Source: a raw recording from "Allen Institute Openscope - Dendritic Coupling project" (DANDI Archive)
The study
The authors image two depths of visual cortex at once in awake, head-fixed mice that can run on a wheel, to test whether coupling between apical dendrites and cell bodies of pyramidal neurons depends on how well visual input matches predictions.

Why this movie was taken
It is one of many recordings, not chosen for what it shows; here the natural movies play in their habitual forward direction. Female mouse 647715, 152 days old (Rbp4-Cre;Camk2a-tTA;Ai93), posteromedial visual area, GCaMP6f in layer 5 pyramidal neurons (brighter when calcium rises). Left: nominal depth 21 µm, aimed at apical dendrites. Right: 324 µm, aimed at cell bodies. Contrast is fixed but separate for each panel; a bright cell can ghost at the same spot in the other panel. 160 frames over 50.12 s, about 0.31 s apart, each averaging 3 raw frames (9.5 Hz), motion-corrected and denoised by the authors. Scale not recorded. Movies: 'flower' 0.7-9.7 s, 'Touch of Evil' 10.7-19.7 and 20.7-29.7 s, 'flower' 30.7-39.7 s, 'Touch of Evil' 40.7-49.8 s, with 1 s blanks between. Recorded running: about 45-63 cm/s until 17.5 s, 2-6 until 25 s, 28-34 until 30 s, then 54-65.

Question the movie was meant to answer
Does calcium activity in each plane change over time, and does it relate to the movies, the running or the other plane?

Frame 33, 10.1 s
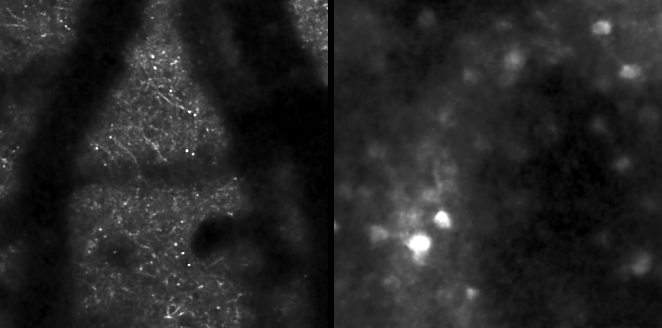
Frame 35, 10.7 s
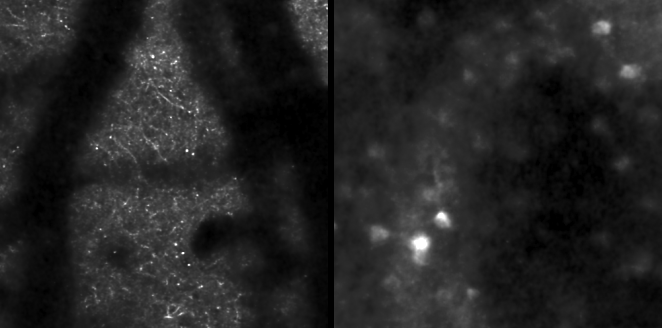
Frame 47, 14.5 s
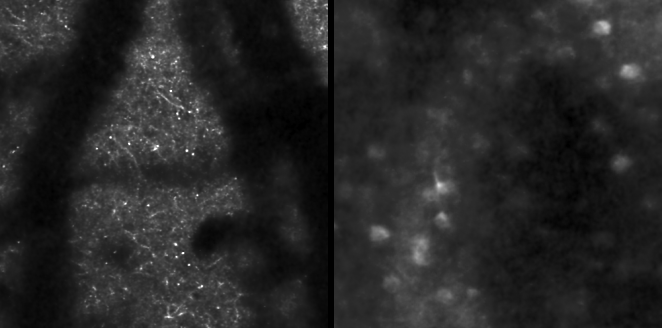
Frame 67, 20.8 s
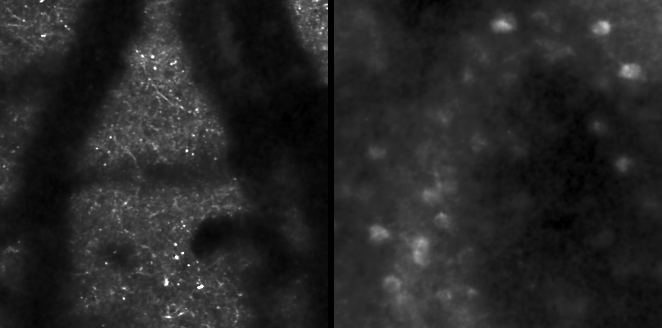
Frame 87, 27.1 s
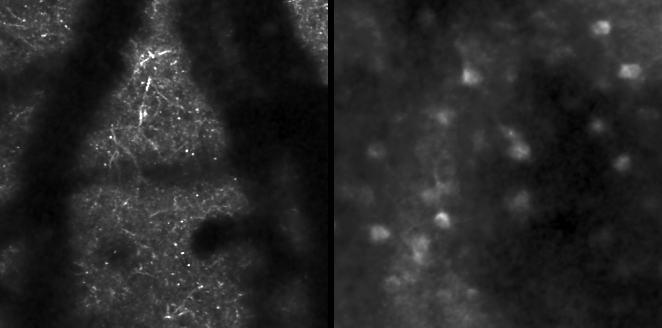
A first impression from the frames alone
A neuron fires just after 'flower' ends and again early in the next clip. Seen: it surges at 10.1 and 40.0 s, 0.3-0.4 s after both 'flower' endings, and fires 0.4-0.7 s into all three 'Touch of Evil' showings (11.3, 21.1-21.4, 41.3 s). It gives no comparable surge when the first two 'Touch of Evil' showings end. Both 'flower' showings here were followed by 'Touch of Evil'. Inference: it may signal a learned transition, a clip-specific offset, or the last scenes of 'flower'; the movie cannot separate these.

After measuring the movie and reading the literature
A neuron fires when certain film clips end
One nerve cell in a mouse's visual cortex brightened just after 7 of 8 film endings of other kinds, but after none of 7 normal endings of 'Touch of Evil', and did so even when a different film came next, so it more likely reports a visual change than a learned expectation of the next film.

The first reader saw one cell body in area PM, in mice labelled for layer 5, surge after both 'flower' clips and again early in each 'Touch of Evil' (ToE). The pixels agree: 2 of 2 flower ends (+219, +163, frame noise about 7), 3 of 3 ToE starts, 0 of 3 ToE ends, the last seen for one frame. The pattern survives neuropil subtraction and changes of the measured region. The cell also fires mid-clip, which the reader missed.

What could not be tested comes first. I had no stimulus frames, luminance, gaze or receptive field, so the cause is inference; and averaging plus denoising cannot separate the clip's last ~0.2 s from the blank.

The reader thought the movie could not separate a learned transition, a clip offset and flower's last scenes. Two more recordings of this mouse help, because the same field was imaged one day before and three days after and the cell can be matched by position and neighbours. On day 155 it fires at 4 of 4 ends other than forward ToE, including worms followed by flower, and not at the one forward ToE end. Day 151 is thin: the cell is nearly silent, flower's end gives the largest value but on the last frame, a worms end fails, three forward ToE ends give nothing, and three ToE starts also fail. In all, 7 of 8 other ends and 0 of 7 forward ToE ends. Within-session label permutation gives p=0.002 overall and p=0.02 without the discovery clip. The grouping was made after seeing the traces.

Seen, then: in one cell, the burst is tied to the ends of several films, recurs across sessions and does not need a following ToE. That weakens the learned flower-to-ToE idea and flower's last scene as sole accounts. Inferred: an OFF-type or transient visual response to particular image changes (about 65%). Against it stands one result: an altered, reversed-then-forward ToE ended with a burst where forward ToE did not. If both end on the same frame, preceding context matters; I could not recover the frame order. Running or arousal may set the gain. Other cells showed no clear general end response, so nothing is claimed beyond this cell.

Mean offset-to-gray transients are reported for a related OpenScope dataset (PMC10192216), and offset-preferring cells are common in mouse V1 (PMC9072422). No paper on this dataset was found. This is one more example of a known kind. The deciding checks are the stimulus frames at each clip's end and all repeats in the full sessions.

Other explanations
(1) Learned flower-to-ToE transition (about 4%). For: both flowers here precede ToE, and the one fully seen flower end elsewhere precedes a ToE version. Against: burst at worms end before flower (+146); listed sequences include flower-to-flower and flower-to-worms, though no flower-to-other end was seen for this cell. Test missing: flower followed by another clip for this cell. (2) Flower's closing scene alone (about 5%). For: rise starts at the boundary, timing cannot exclude the last ~0.2 s. Against: worms and altered ToE endings also trigger it. Similar late-scene drive in each of three films is not excluded. (3) Context- or violation-dependent offset signal (about 12%). For: altered versus forward ToE endings in one session. Against: ordinary flower endings also trigger it; 1 altered ToE ending; final frame unknown. (4) Running, arousal or eye movement (about 10%). For: nearly silent on day 151 with the mouse still. Against: full ToE-onset burst at about 2 cm/s on day 152. Running is known only as 2.5 s means; pupil and gaze unavailable, so untested at the needed timing. (5) Artefact, mis-match of cells or chance (about 4%). Against: checks.

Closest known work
Nearest: PMC10192216 (opened by keyword): earlier OpenScope data from pyramidal somata and apical dendrites in mouse visual cortex; reports calcium transients at stimulus offset to gray. Same: offset-to-blank response by two-photon imaging. Differs: Gabors and visual flow, averages across ROIs, no films or clip selectivity. What is left as new is only one PM layer 5 cell, followed over three sessions, that responds at some film ends and not at forward ToE ends. PMC9072422 (opened by keyword): mouse V1 cells prefer onset or offset of luminance; 55% OFF, 18% both. Differs: V1, mapped receptive fields. PMC11289260 (opened by keyword): response shape at offset to gray depends on locomotion in V1 units; dot fields. PMC8397750 (opened by keyword): V1 cells respond to a Touch of Evil clip in sparse episodes, stable in time but unstable in gain over weeks; passages read describe no offset response. PMC10619982 (opened by keyword): movie tuning in visual and hippocampal neurons; no offset response in passages read. PMC11933010 (opened, no keyword match).

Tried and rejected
Screen luminance from leak in the darkest pixels: no step at clip boundaries, unusable. Frame order of reversed ToE from population similarity: the forward-forward control was weak and inconsistent and drift dominated, so inconclusive. A general population offset response: fraction of deep-plane cells responding was 0.15 at the first flower end (null 95% 0.13), 0.02 at the second, 0.13 at three day-155 ends (null 95% 0.129), no clear enrichment. Neighbour B fired at the first flower end and two day-155 ends, but not at the second flower end. 'Fires at every clip start': no clear burst at any flower or worms start that could be scored, and only 4 of 7 forward ToE starts. 'Fires only at boundaries': several mid-clip peaks.

